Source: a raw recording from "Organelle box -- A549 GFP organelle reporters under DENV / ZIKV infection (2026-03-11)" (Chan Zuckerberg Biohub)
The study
Live A549 human lung adenocarcinoma cells, each well carrying one GFP-tagged organelle marker, were imaged in 3D every 6 h on a spinning-disk confocal in uninfected, Dengue-virus and Zika-virus wells. The collection pairs organelle reporters with label-free phase. With this marker there are 9 Zika fields (well D2), 9 Dengue fields (C2) and 17 uninfected fields (A2, B2).

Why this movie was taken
It is one Zika-well field (D2) among many, not chosen for what it shows. Left: GFP-tagged LAMP1, a lysosome marker, as a maximum projection that may not span the cells' whole depth, shown with gamma 0.7; the brightest parts can saturate. Right: one plane of phase reconstructed from brightfield. Scale 0.353 µm per pixel. Four frames, at 0, 6, 12 and 18 h after the first; filming began a few hours after virus was added, exact delay and dose not given. No channel reports which cells are infected. Cells can move, divide or detach unseen between frames. Bleaching, drift and focus are uncorrected, and fields of one well may overlap.

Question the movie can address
Do the LAMP1 signal, cell shape and cell number in this field change over 18 h, and does any change differ from that in uninfected wells?

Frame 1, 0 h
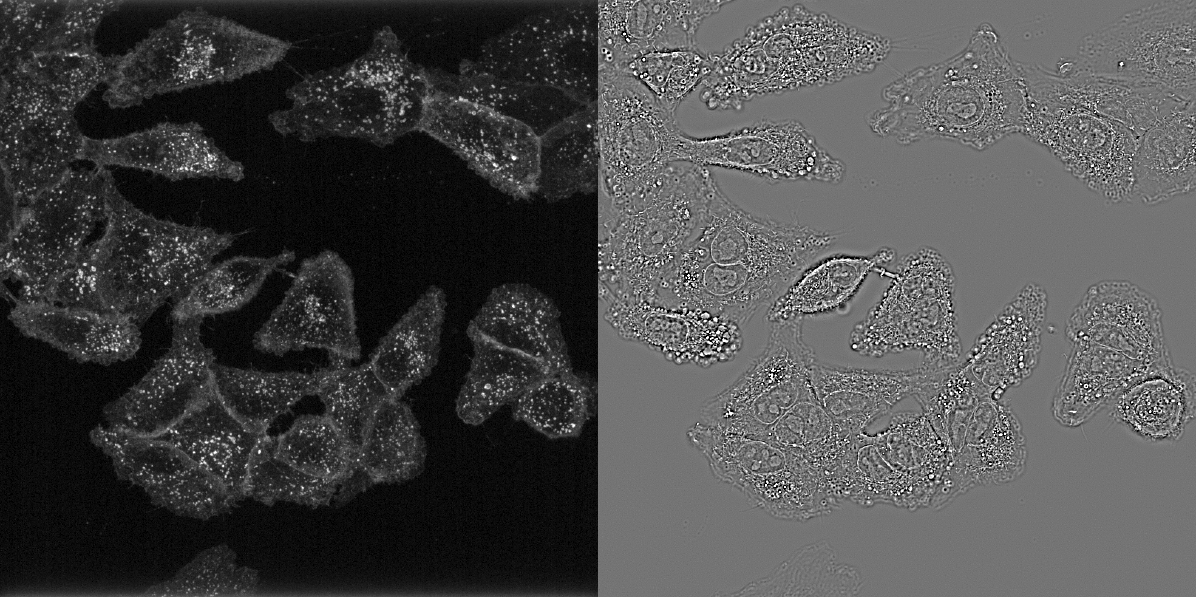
These A549 cells are epithelial lung carcinoma cells growing as loose islands with open space around them. LAMP1, a heavily glycosylated membrane protein, lines late endosomes and lysosomes, the acidic compartments that digest endocytosed and autophagic cargo. Motors carry these organelles along microtubules, inward toward the nucleus or out to the periphery. Here LAMP1 marks many separate puncta, scattered through flat cells and crowded beside the nucleus or toward one end in several elongated ones. One cell in the left-hand island holds larger, ring-like vesicles, probably swollen endolysosomes whose membrane is resolved from the lumen. Fainter LAMP1 outlines cell edges and contacts, consistent with some of the tagged protein residing at the plasma membrane, perhaps increased by overexpression.

In other work, Zika enters by endocytosis, fuses from acidified endosomes and replicates on remodelled ER, so lysosomes could be affected through entry, autophagy or later stress. The experiment asks whether they shift as infection proceeds.

A few hours after virus addition, most cells are spread and attached, with intact nuclei and nucleoli in phase; a spindle-shaped cell and a compact, rounder one stand out. Neither shape identifies infection, and uninfected A549 cells vary similarly, so this frame is a starting point rather than evidence of a viral effect.

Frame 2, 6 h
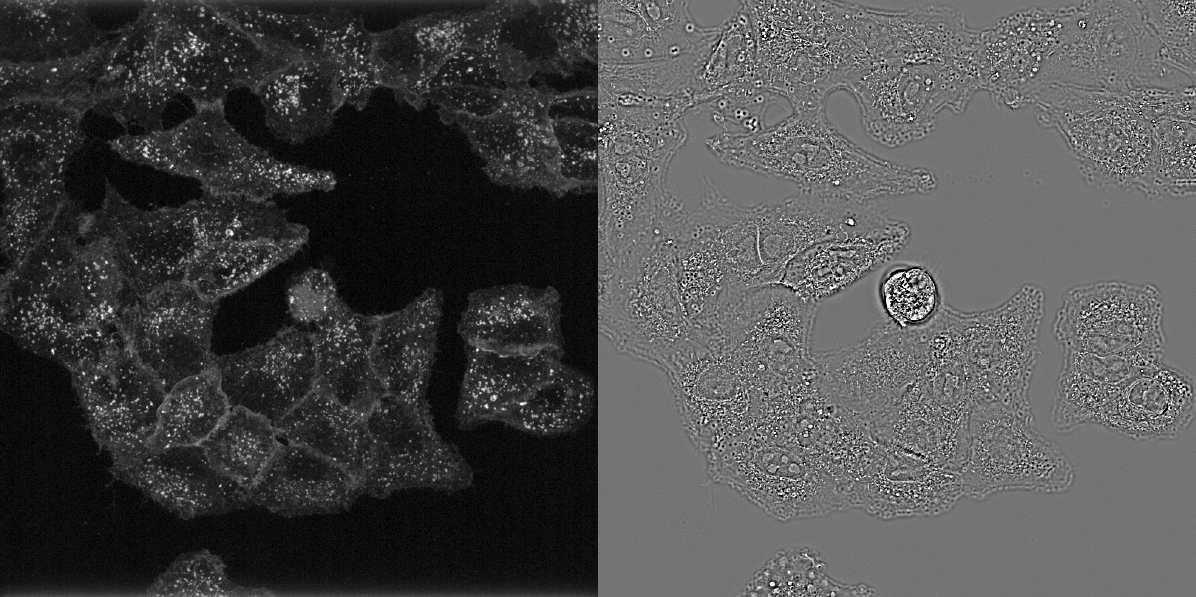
Over these 6 h the A549 cells keep spreading and migrating, and separate islands join into a more continuous sheet, raising the cell-covered area from about 58% to 66%. Cells along the upper edge now bridge the former gap, the left and lower islands share broad contacts, and the compact cell in the small right-hand island has flattened. Probably the former spindle-shaped cell now lies compactly along the edge of the left island. Crawling and adhesion evidently still work, so this field shows no general cytopathic collapse.

LAMP1 remains in discrete puncta, so there is no sign of mass lysosomal loss. In what is probably the same elongated cell, they have shifted from one crowded end to both sides of the nucleus, consistent with microtubule transport as the cell spreads. One flat cell holds a bright ring, perhaps a swollen endolysosome.

One cell, about 20 µm across, is rounded and refractile where the separate triangular cell lay at 0 h, and may be that cell. A LAMP1 haze fills its body, with few puncta. Smooth rounded cells in uninfected wells instead keep crisp puncta around a dark centre, which makes mitosis somewhat less likely here than detachment or death; without a DNA or viral marker, neither division nor infection can be assigned.

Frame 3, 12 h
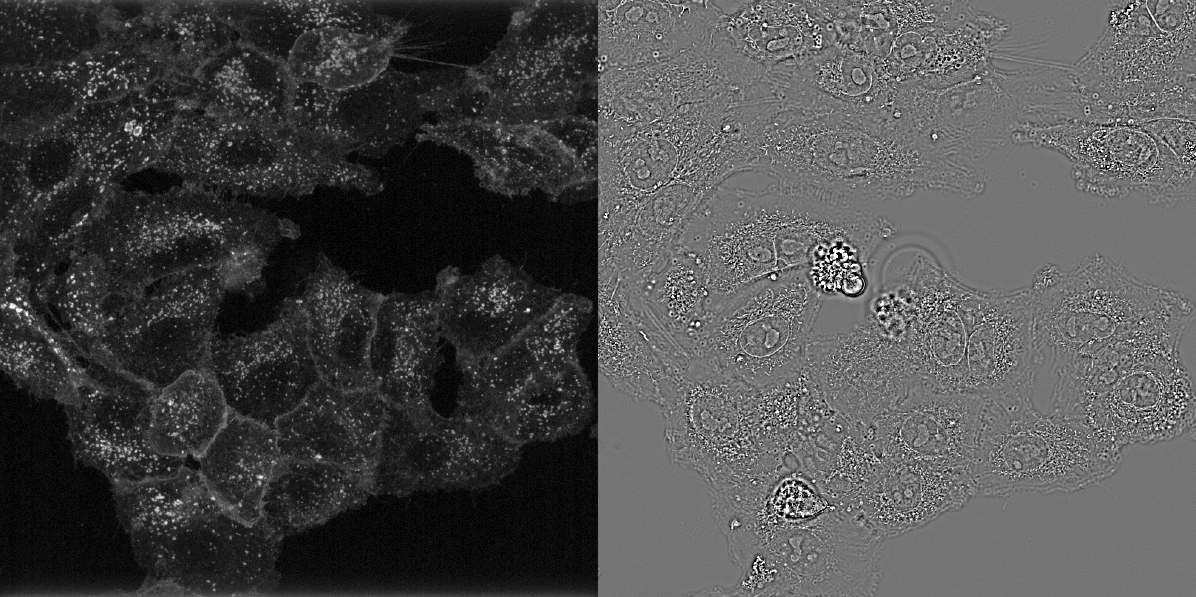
The A549 sheet keeps spreading, now covering about three quarters of the field. The small right-hand island has joined the central one, the isolated cell at the bottom now has neighbours, and the elongated cell near the upper gap has probably flattened into the sheet, its lysosomes scattered around the nucleus instead of packed toward its ends. At the upper edge, though, the band joined at 6 h has partly parted, and retraction fibres span the new opening.

Two granular, refractile clumps now flank the central gap. The lower one lies where the rounded cell sat, beside a large, faint, bleb-like outline, and carries little LAMP1. The upper one lies over the spot held at 6 h by the compact cell on the edge of the left island, whose nucleus is no longer seen there, and carries a diffuse LAMP1 haze. They look more like dying cells than daughters respreading after mitosis, so probably two neighbouring cells have died, though neither fate was filmed. A third dark, contracted body has appeared in the lower island.

Most cells keep discrete LAMP1 puncta, and a pair of large rings in one upper-left cell suggests only local endolysosome swelling. The deaths could be viral or ordinary turnover. In other work wild-type A549 cells resisted low-dose Zika killing for days (PMC7349056), so an early viral cause should not be presumed.

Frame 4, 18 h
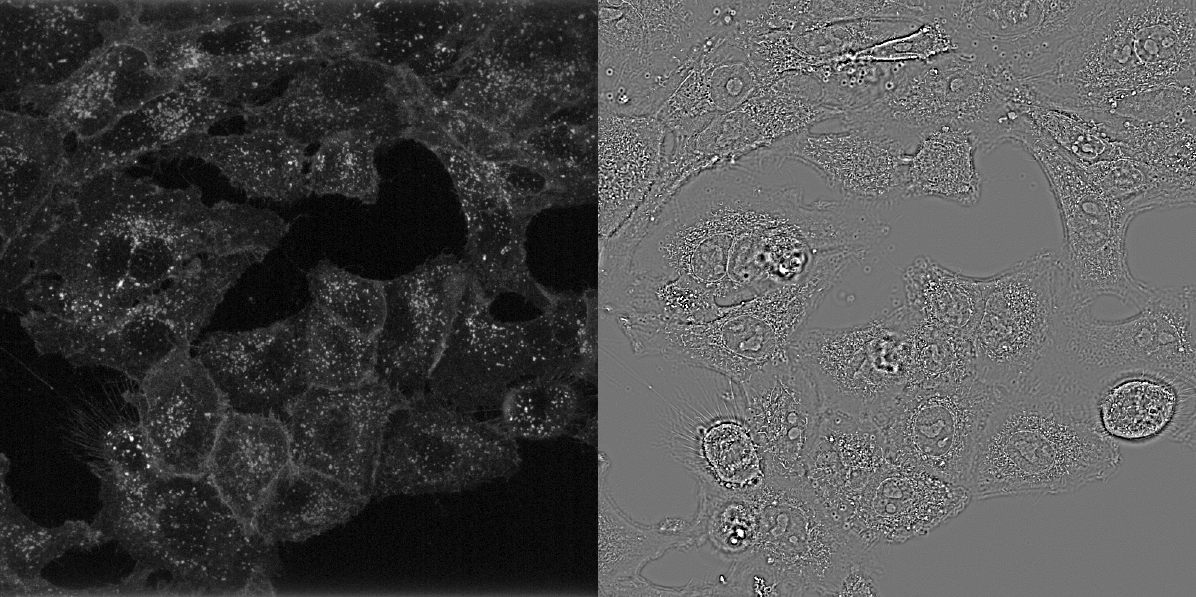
The A549 sheet is rearranging rather than simply closing. Cells at the upper right have stretched down to bridge toward the right side of the central island, while contacts at the left edge have parted and opened a new gap.

Beside that gap, a cell has rounded up, leaving a fan of LAMP1-positive retraction fibres where its membrane stayed attached. Its lysosomes are bright spots around a dark centre. A second smooth, rounded cell sits at the right edge, also keeping distinct puncta. In an uninfected well, a rounded cell with the same fibres and puncta was replaced within 6 h by two flat cells sharing its unusually strong LAMP1, probably its daughters. Mitotic rounding is therefore the likelier reading for both, but without a DNA marker detachment is not excluded.

The refractile clumps have left the gap, and compact granular bodies now overlie or sit inside nearby cells, possibly dead-cell debris being engulfed. No bright LAMP1 rim surrounds them, so fusion with lysosomes is not shown.

Most flat cells still hold discrete puncta, often around the nucleus, and cells cover about 80% of the field, so no field-wide lysosomal collapse or cell loss is evident by 18 h. Puncta have dimmed to a similar degree as in uninfected fields, which argues against a Zika-specific loss of LAMP1.

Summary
A549 lung carcinoma cells crawl and spread, while microtubule motors distribute their lysosomes. LAMP1 marks late endosomes and lysosomes, with some signal at cell edges. At 0 h the cells formed loose islands with scattered or clustered puncta. By 6 h islands were joining, and one cell had rounded and turned refractile, with diffuse LAMP1. By 12 h the right-hand island had merged with the central one, and two granular clumps flanked the gap, one where the rounded cell had been and one where a compact neighbour had been, so probably two cells had died. By 18 h cells bridged the upper right while contacts parted at the left. Two cells had rounded with puncta retained, probably for mitosis, and compact bodies overlay or lay within flat neighbours. Most cells stayed attached with discrete puncta. Zika is known to enter by endocytosis and replicate on ER, but nothing here shows which cells, if any, were infected.

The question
Partly. Most cells keep a punctate LAMP1 pattern, and large rings are confined to a few. The brighter puncta lose about 30% of their contrast over 18 h, against roughly 20 to 40% in four uninfected fields from two wells, and puncta per cell area fall about 10% here and 4 to 13% there. No Zika-specific LAMP1 change is therefore detected; bleaching, focus and flattening could explain the shared dimming. Cells spread, merge and rearrange, and a few round up. Cell cover rises from about 58% to 80%, a gain of 22 percentage points against 13 to 21 in the uninfected fields, and nuclei visible by eye rise from roughly 27 to 34, though division cannot be separated from migration into view. Rounding with puncta retained occurs in uninfected wells too. Refractile dying-looking clumps appear here and once in another Zika field, with no equally strong example in the uninfected fields checked. That is too few to show viral killing, since the fields differ in density, come from few wells and lack an infection marker.

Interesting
1. Neighbours may engulf dead cells. The clumps at the gap at 12 h are gone by 18 h, when granular bodies lie over two nearby cells, one beside a nucleus. Neither body has a bright LAMP1 rim, so the debris may simply lie on top or not have reached lysosomes. Airway epithelial cells can ingest apoptotic cells (PMC7448217), and a granular body lies over or in a cell in an uninfected field, so this need not be viral. Confidence is low to moderate; frequent 3D imaging with a pH-sensitive debris dye and viral staining would test it.

2. The large left-hand cell appears to hold two nuclei throughout: paired nuclei lie pressed together in what is probably the same cell at 0, 6, 12 and 18 h, with no clear LAMP1 border between them, and at 18 h puncta gather between and above them. It was thus probably binucleate before filming began, with lysosomes around a shared microtubule centre, though two overlapping cells remain possible. Confidence is moderate; DNA, membrane and centrosome labels would decide, and uninfected counts would show how common it is.

3. A few lower-island cells show strong LAMP1 edges, already along contacts at 0 h and clearest around two cells from 6 h on. They may express more reporter, deliver more lysosomal membrane to the surface, or have taller contacts. Uninfected cells show bright edges too, so infection is not needed to explain it. Antibody labelling of surface LAMP1 in unpermeabilised cells, normalised to total GFP, would help.

